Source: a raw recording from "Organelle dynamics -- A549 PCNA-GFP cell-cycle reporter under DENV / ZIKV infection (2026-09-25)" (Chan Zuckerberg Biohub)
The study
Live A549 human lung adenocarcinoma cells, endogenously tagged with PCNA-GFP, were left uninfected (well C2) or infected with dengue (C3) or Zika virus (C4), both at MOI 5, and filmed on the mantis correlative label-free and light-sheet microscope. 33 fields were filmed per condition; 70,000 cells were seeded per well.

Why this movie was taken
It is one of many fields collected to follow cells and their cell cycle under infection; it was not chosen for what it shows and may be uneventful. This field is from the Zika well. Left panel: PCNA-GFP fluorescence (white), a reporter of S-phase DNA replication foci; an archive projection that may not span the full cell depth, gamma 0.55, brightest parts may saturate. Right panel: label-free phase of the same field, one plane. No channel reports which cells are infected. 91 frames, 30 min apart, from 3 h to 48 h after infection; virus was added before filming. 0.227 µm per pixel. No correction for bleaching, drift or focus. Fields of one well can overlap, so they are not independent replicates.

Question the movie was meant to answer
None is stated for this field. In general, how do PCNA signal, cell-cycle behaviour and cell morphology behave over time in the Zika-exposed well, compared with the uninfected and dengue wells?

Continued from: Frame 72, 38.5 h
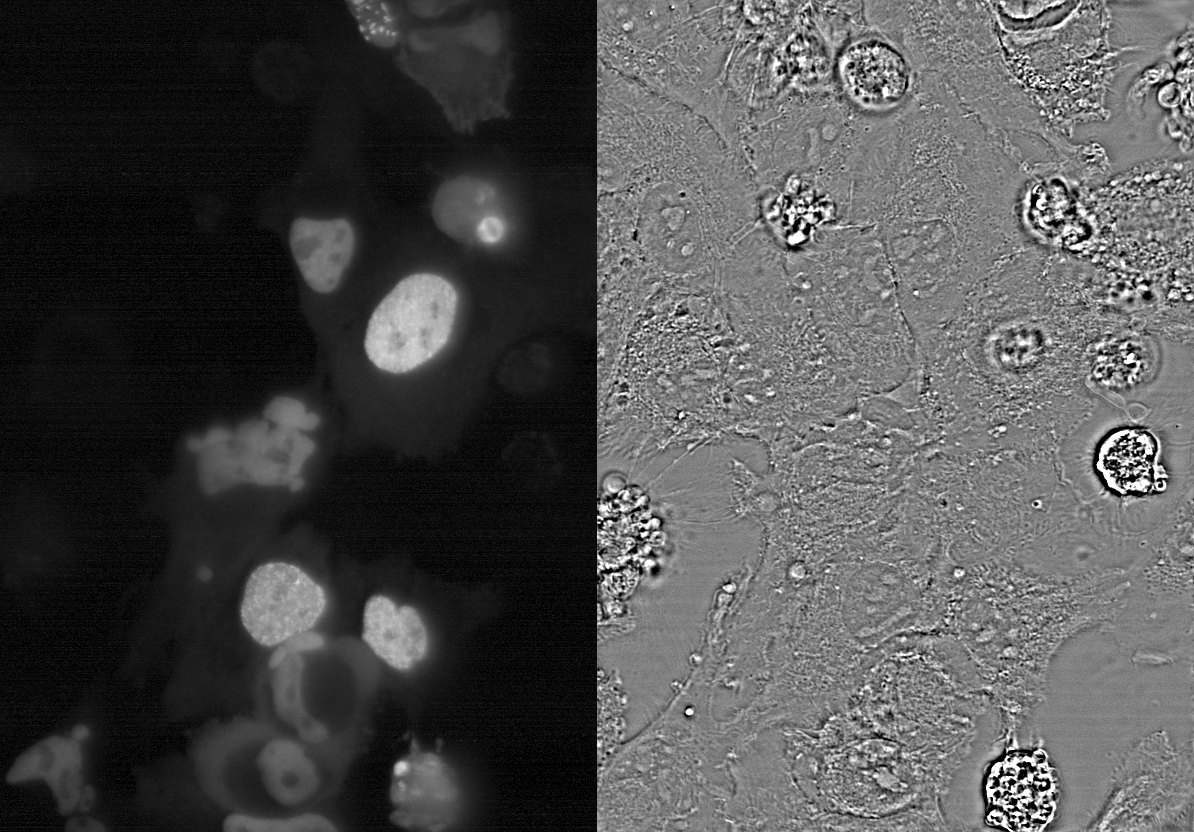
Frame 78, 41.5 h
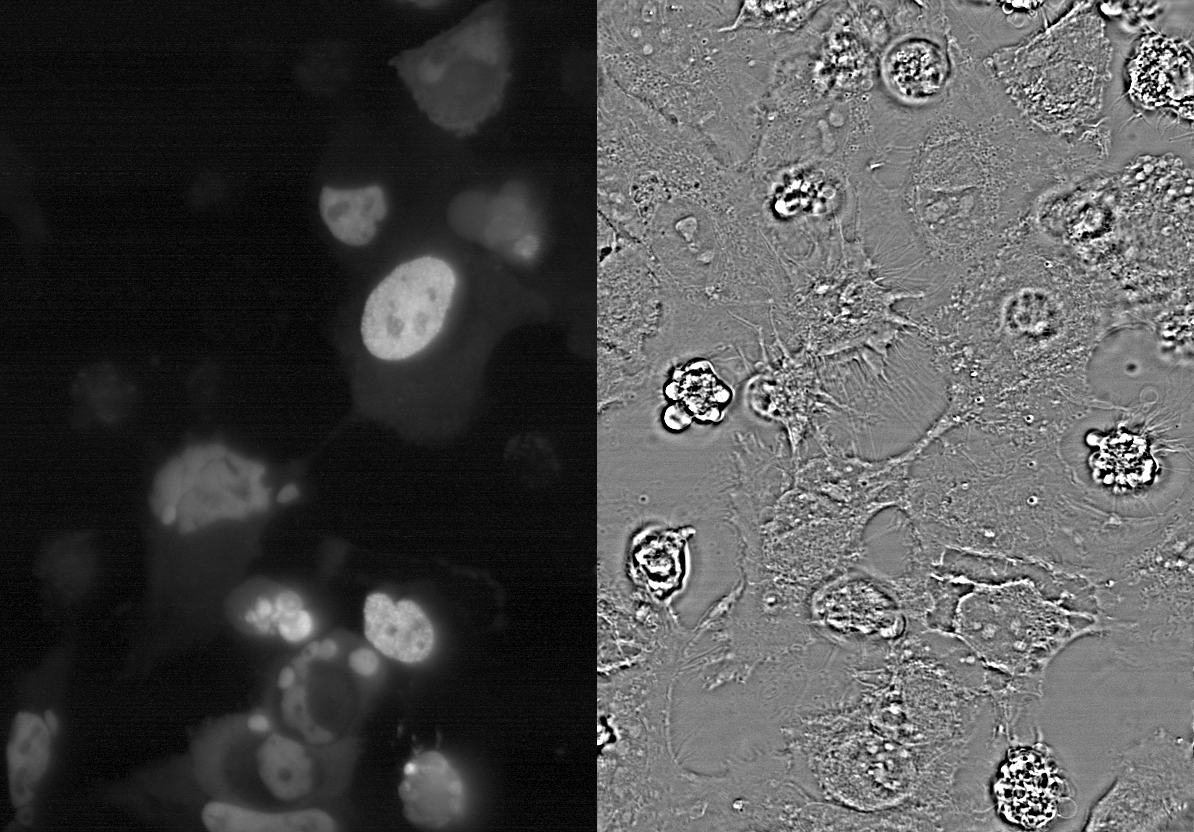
A lower-group cell stops replicating and dies within an hour. Its topmost nucleus still holds PCNA foci at 38.5 h. By 39 h PCNA is smooth around sharply dark nucleoli, and by 39.5 h the cell has rounded and its nucleus has broken into bright globules with PCNA leaking into the cytoplasm. This speed fits apoptosis with nuclear fragmentation. Foci loss so close to collapse, with no late-S clusters first, suggests replication shut down as death began, although S could just have finished.

The neighbour's bent nucleus also splits, into round PCNA-containing bodies around the persisting PCNA-poor region. That cell stays spread, so this may be nuclear budding or rupture rather than apoptosis. The dead cell's sister is now outlined by clear, sharp-edged spaces from 40 h, either vacuoles or gaps left by retraction.

The delayed-G2 cell's ragged nucleus compacts and sheds a small body by 40 h, still without dividing. Untagged cells bleb or retract onto spiky fibres, opening gaps in the island. The large nucleus stays intact with nearly uniform PCNA. Zika remains a plausible, unproven cause.

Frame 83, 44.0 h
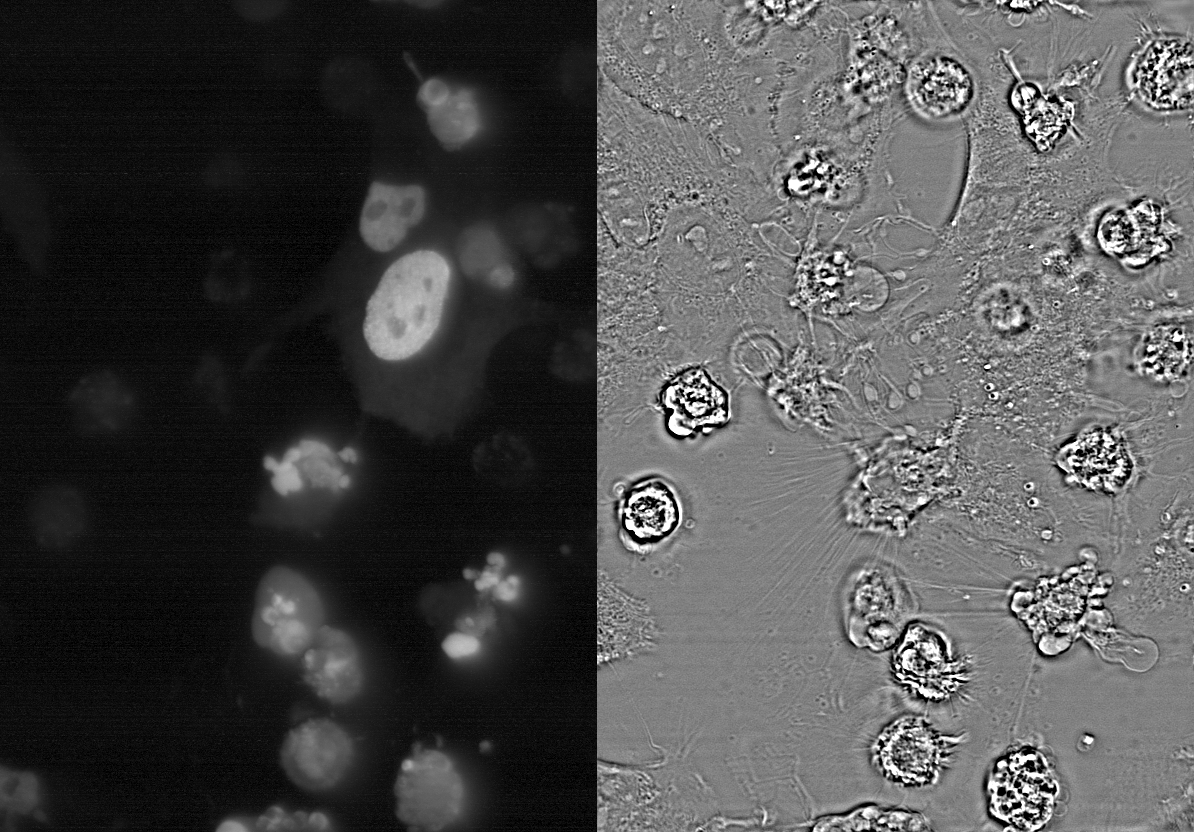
Death now sweeps through the lower group, and cells with severe nuclear distortion finally succumb. The cell with the budded nucleus stays spread until 42.5 h, so budding preceded its collapse. By 43 h it and its lower neighbour have retracted together, and by 43.5 h both are spheres with PCNA dispersed through them. Both were born at about 5 h and were not seen to form S-phase foci. The cell at the lower edge, which finished S by 35 h, breaks into PCNA-rich bodies at 42 h without a visible division.

The adjacent cell, in S from 28.5 h, keeps a patchy but fading PCNA texture through 43.5 h. By 44 h its nucleus is bright globules and its cytoplasm blebs, so it may have died without finishing replication. The delayed-G2 cell's ragged nucleus also breaks up by 44 h as the cell retracts onto long fibres, having never been seen to divide. A tagged cell at the island's top goes from flat to blebbing between 42.5 and 43 h. Such abrupt endings fit caspase-driven apoptosis.

The large nucleus and its indented neighbour survive, so vulnerability differs between cells. The clustering of deaths is compatible with late Zika cytopathology, but loss of neighbour contacts or culture stress could contribute.

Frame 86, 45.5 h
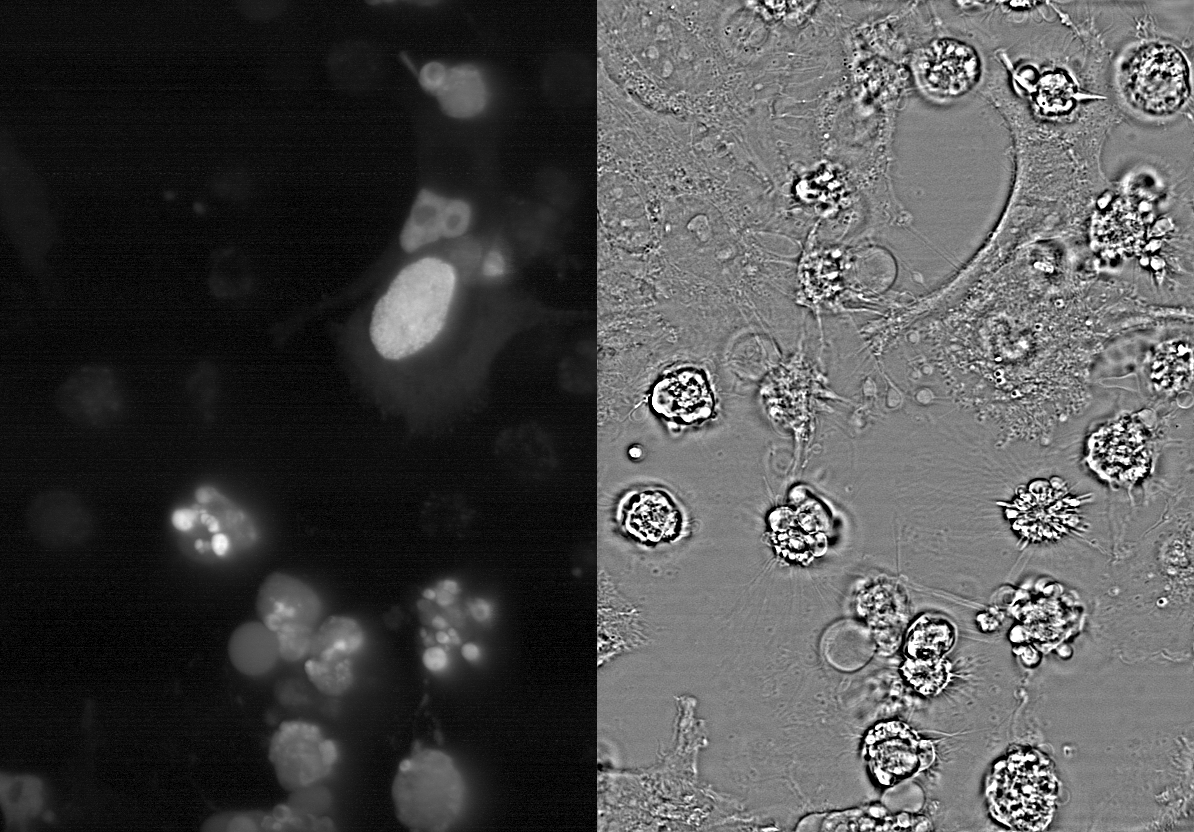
The delayed-G2 cell completes apoptosis without ever having been seen to divide. Its ragged nucleus breaks into brighter, rounder PCNA-containing globules by 44.5 h as the cell blebs, and by 45 h the cell has pulled off its long fibres and moved away from the island as a compact body. A flat, nearly untagged cell nearby becomes a rosette of blebs by 45 h, widening the gap.

One dead lower-group cell balloons: by 45 h a smooth, clear bubble evenly filled with PCNA bulges from it, and another emerges beside the lowest pair by 45.5 h. This suggests swelling and secondary necrosis, although membrane around the bubbles still retains soluble protein.

The large nucleus survives, its cell spreading a frilled margin, but its dark nucleoli fade by 45 h. Prophase is possible, yet the cell stays spread and the nucleus is shrinking rather than enlarging; nucleolar disruption or a focus change could also explain this. Its indented neighbour becomes more deeply lobed. Zika's role remains unproven.

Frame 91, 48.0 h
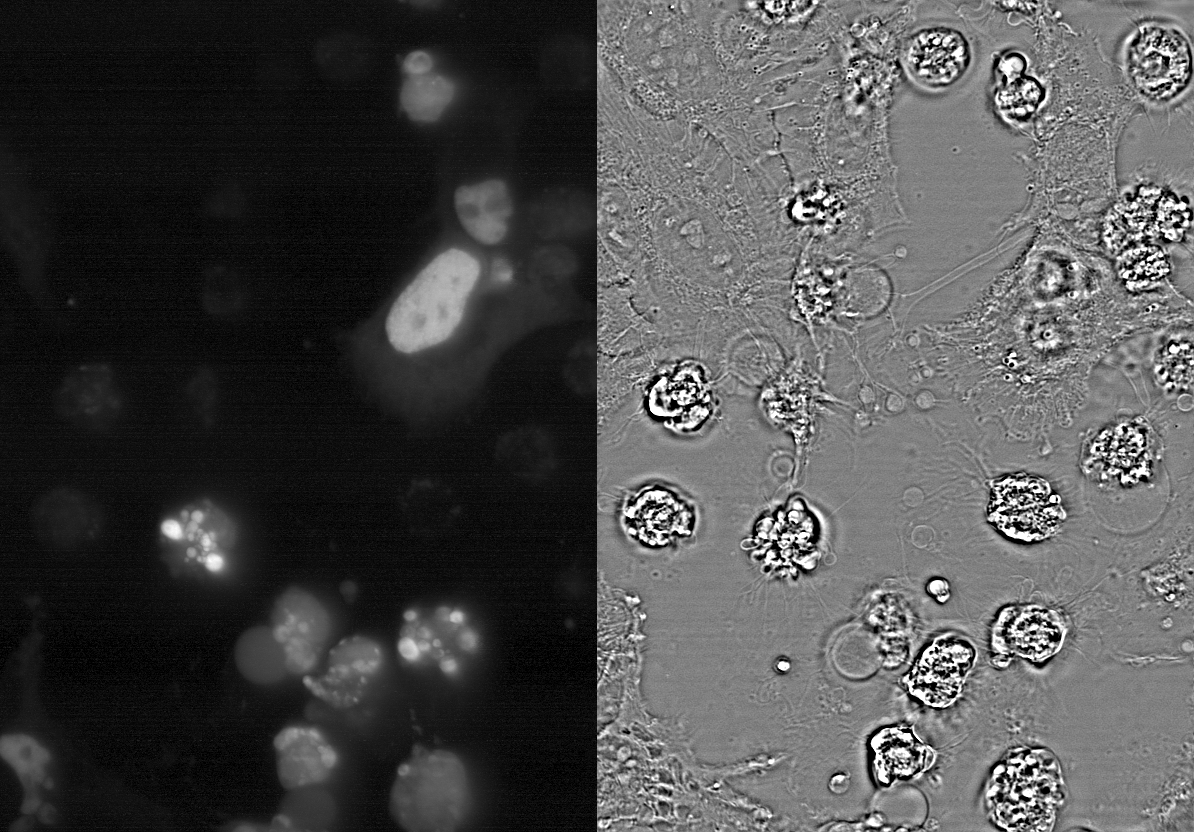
The large surviving nucleus keeps its envelope and does not enter mitosis. Dark nucleoli re-emerge from 47 h and are distinct by 48 h, while PCNA is smooth between them. This argues against the prophase reading at 45.5 h. With no foci left and no division, the cell may be held in G2, though a focus shift could contribute to the nucleolar change. Its cell withdraws a thin process but stays spread. The indented neighbour, a wedge-cell daughter, has its nucleus gathered into closely packed lobes separated by deep clefts, still holding PCNA, so it is distorted rather than fragmenting apoptotically. It has not been seen to form S-phase foci since its birth at 10 h. What is probably its sister's fragmented nucleus also persists at the field's edge, still holding PCNA.

Dead cells continue to break down. The delayed-G2 cell's remains retain bright globules amid smaller ones, and the adjacent lower-group corpse contracts by 47.5 h. An untagged right-hand cell inflates a large clear bubble from 46 h, probably secondary necrosis, yet the older lower-group bubble still retains PCNA, so its membrane has not fully ruptured.

By 48 h death and nuclear distortion dominate the tagged cells, but comparison with the uninfected and dengue wells is needed to attribute this to Zika.

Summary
PCNA-GFP reports replication: clamps loaded onto DNA form foci in S phase, and the soluble pool is diffuse in G1 and G2. Until about 19 h the Zika-exposed A549 cells cycled competently. The wedge-shaped cell finished S by about 7 h and divided by 10 h. A lower-group cell finished S at 15 h and divided by 17 h; its daughters entered S at 22.5 and 28.5 h. Other nuclei entered S at about 9.5 and 18 h. A blebbing cell at 5.5 h was dividing, not dying, and an untagged cell still divided at 23 h.

From 16.5 h one G1 daughter's nucleus became lobed, then apparently fragmented, while retaining PCNA, probably to 48 h. Apoptosis-like deaths began at 19.5 h and became frequent. PCNA-excluding compartments, probably vacuoles, opened from 28 h and mostly closed by 37.5 h. One cell that finished S by 28.5 h stayed undivided, grew a ragged nucleus and died by 45 h. Deaths swept the lower group from 39 to 44 h, with blebbing, PCNA-rich globules and later clear bubbles suggesting secondary necrosis. At 48 h a large, intact nucleus and its lobed neighbour remained among corpses and some surviving, mostly untagged cells.

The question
The movie answers partly. Early replication and division look normal (3 to 17 h; S-phase foci at 13.5 h). Later, two tagged cells finished S (28.5 and 35 h) and died 7 to 16 h later without a visible division, suggesting G2 delay. The last tagged division seen whole ended by 17 h; another at the top edge probably followed at 25.5 to 27 h. Nuclear distortion (23.5 and 38.5 h), vacuolation (29 to 36 h) and widespread death (39 to 48 h) follow.

In sampled frames of three uninfected fields, cells stayed nearly confluent with few corpses and were still dividing at 40 to 48 h; one tagged cell finished S at about 34.5 h and had divided by 36.5 h. A second Zika field also accumulated corpses from 33 h, and one dengue field showed fewer. This supports an infection effect on death and probably on G2 exit, but the comparison is small and uncounted. S length is weaker evidence: one S phase here took about 18.5 h, but one uninfected nucleus took nearly as long (about 15 h). Wild-type A549 cells survived low-dose Zika in other work (PMC7349056), so dose and cell line matter. Infected cells are unmarked, and some identities at the field's edge are uncertain.

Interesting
1. The large island nucleus entered S at 18 h, doubled in area by about 28 h, then lost its foci gradually, to near-diffuse PCNA by about 37 h, without bright late-S clusters or mitosis. An uninfected large nucleus faded similarly and stayed undivided, so this may not be viral. Stalled forks, slow completion or G2 exit could explain it. The fading is secure; its meaning is not. EdU pulses, DNA-content measurement and γH2AX staining at fixed endpoints would separate these.

2. One daughter's nucleus budded for hours while the cell stayed spread and PCNA stayed nuclear, so this was probably not apoptosis. Neither wedge daughter was seen to enter S in up to 38 h. Lamina weakness, cytoskeletal squeezing or a chromosome-segregation error could explain it; misshapen daughters also appeared in an uninfected field. I am confident of the budding and unsure of the cause. Lamin and viral-antigen staining, live nuclear-envelope markers and cytoskeletal inhibitors, compared across wells, would help.

3. Vacuolation was reversible in one cell (33 to 36 h), yet that cell never visibly divided and later died, while another collapsed soon after swelling. Zika causes ER-derived vacuoles and non-apoptotic death in other cells (PMC6971992), but most deaths here bleb like apoptosis. The round PCNA-poor region that bends one nucleus is granular, not clear, and predates the vacuoles, so it is a separate structure, possibly organelle-rich or viral. ER and viral double-stranded RNA markers, a live Zika reporter and caspase inhibition could test these.

